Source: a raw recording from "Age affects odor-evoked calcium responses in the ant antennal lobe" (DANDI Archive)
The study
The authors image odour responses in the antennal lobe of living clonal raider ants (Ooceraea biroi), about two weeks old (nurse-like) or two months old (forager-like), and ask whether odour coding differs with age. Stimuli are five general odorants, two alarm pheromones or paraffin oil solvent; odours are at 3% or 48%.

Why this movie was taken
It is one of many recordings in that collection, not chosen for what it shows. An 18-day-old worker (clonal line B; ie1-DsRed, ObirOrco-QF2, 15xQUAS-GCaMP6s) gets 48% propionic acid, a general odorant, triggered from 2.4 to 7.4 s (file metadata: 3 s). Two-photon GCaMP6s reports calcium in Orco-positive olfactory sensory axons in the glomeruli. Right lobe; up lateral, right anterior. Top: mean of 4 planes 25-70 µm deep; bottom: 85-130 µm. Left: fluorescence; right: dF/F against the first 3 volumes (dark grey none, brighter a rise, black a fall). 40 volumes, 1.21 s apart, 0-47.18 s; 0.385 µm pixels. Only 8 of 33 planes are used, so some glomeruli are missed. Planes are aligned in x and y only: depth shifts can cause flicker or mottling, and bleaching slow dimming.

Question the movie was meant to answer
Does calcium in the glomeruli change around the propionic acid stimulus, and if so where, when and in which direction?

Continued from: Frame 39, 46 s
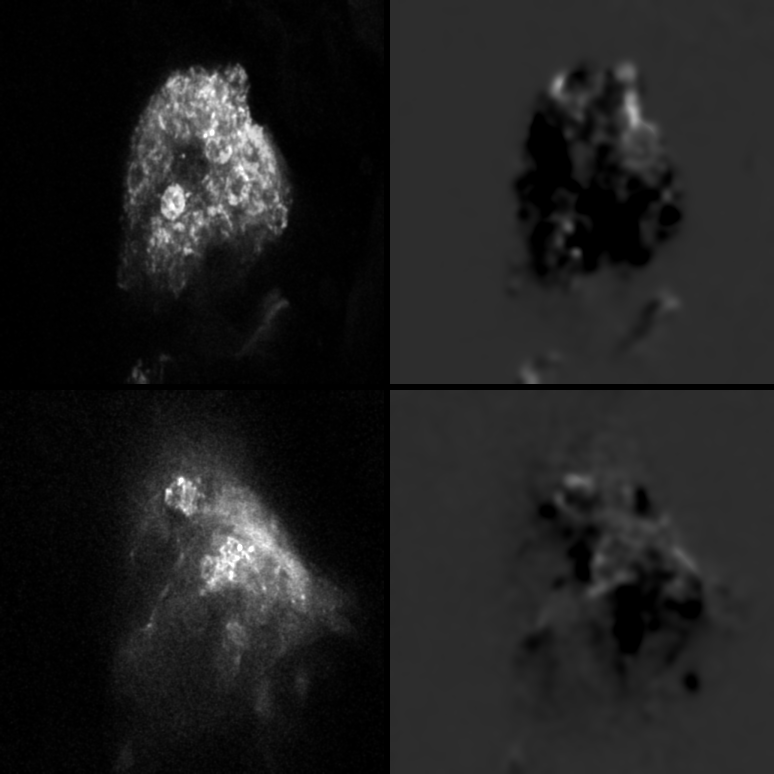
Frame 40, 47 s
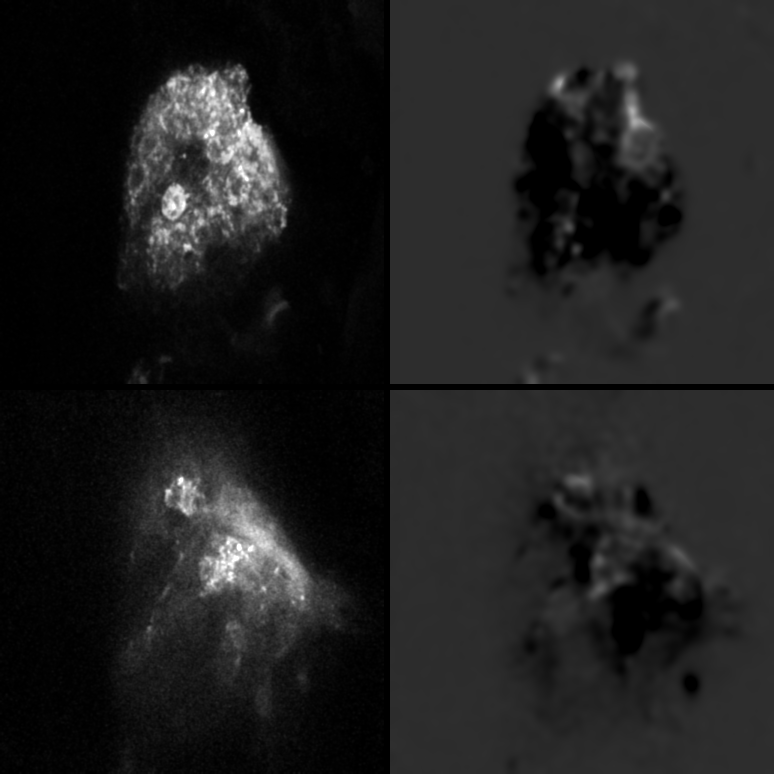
The sensory axons end the recording about 40 s after valve closure with the anterior patch at baseline and the posterolateral patch still about 45% down. The anterolateral glomerulus brightens a little more, now across its interior as well as its rim. Spontaneous spiking could add calcium there, but nearby rings blur and the strand outside the lobe loses most of its length in the same volume, so a shifted section is more likely.

Deeper, the posterior fibre breaks into beads and the dip spreads anteriorly from the rounded body, again joining the wider loss. The central cluster keeps its slight rise along its posterior edge, so its signal does not simply follow that spread.

Overall, this movie gives no clear whole-glomerulus excitation by propionic acid; the early rises are confined to lateral edges and rims where tissue shifted. Falls dominate and have different histories. The medial dip begins before odour could act and reverses with tissue movement, whereas the anterior patch falls smoothly after the trigger, is lowest at about 13-19 s and recovers by 40 s. That course fits prolonged inhibition but also slow displacement. Weak responses or activity in unsampled glomeruli cannot be excluded, so this is not proof that the ant failed to detect the odour.

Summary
In the ant's antennal lobe, Orco-positive sensory axons end in glomeruli. Odour-driven spikes would raise terminal calcium there and brighten GCaMP6s. Calcium can also fall: in *Drosophila*, some odours close constitutively active receptors [PMC5676773], and in cockroaches GABAergic neurons synapse onto sensory axons [PMC7872951].

No whole glomerulus showed a clear odour-timed rise. From 8-10 s, thin lateral edges of the superficial lobe and the rim of a deep lateral cluster brightened by about 30-65%, but beside darkening tissue. The deep cluster's total barely changed, and its puncta rearranged, then returned toward their starting pattern as brightness recovered. The edge rises continued for tens of seconds.

The superficial lobe dimmed by about a quarter on average by 15-24 s and partly recovered to about 17% down, so simple bleaching cannot be the whole cause. The medial dip began by 2 s and reversed with nearby structures. The anterior patch behaved differently: it fell smoothly from 5 s, was nearly half down at 13-19 s and returned to baseline by 40 s. A deep rounded body and a posterolateral patch stayed low.

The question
The movie answers this partly. It shows no clear excitation by propionic acid. The reporter can show one in this ant: in another of its recordings, ethylpyrazine evoked a deep rise that began by 7 s and reached about 90%.

The best candidate for an odour-linked change is the anterior fall. The anterior margin also dimmed and recovered in a second propionic acid trial in this ant (about 34% down at 17-19 s, recovered by 36 s) and, with different sizes and speeds, in two other ants (about 34% and 12%). It did not fall comparably during or soon after ethylpyrazine in this ant. One solvent recording from another ant fell about 13%, so the difference is suggestive.

The cause remains uncertain. Local texture at the patch also changed, as it would with a depth shift. The medial and deep dips began too early, reversed with movement or persisted. With only 8 of 33 planes, weak excitation elsewhere remains possible.

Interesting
1. Propionic acid may act mainly through other receptors. In *Drosophila*, ionotropic receptors with the co-receptor Ir8a detect carboxylic acids [PMC8575457], and this reporter would miss neurons lacking Orco. It need not miss all: fly neurons often express *Orco* and *Ir25a* together [PMC9020824]. This is untested here. GCaMP in ionotropic-receptor neurons could test it.

2. The slow anterior fall and recovery may be real inhibition of sensory axons, a depth shift, or perhaps acid lowering the reporter's brightness directly. I cannot choose. Repeated acid, other odour and solvent trials in the same ant with three-dimensional registration, using the DsRed if it labels this tissue, would separate calcium from movement, and a pH reporter would test the last idea.

3. Terminals seem to be arranged differently with depth: rings around a dark central hollow superficially, clustered puncta deeper. These may be distinct glomerular classes, and the hollow may be Orco-negative neuropil or a tract. The contrast is clear, its meaning uncertain. Synaptic and Orco staining with tracing of single axons would test this.

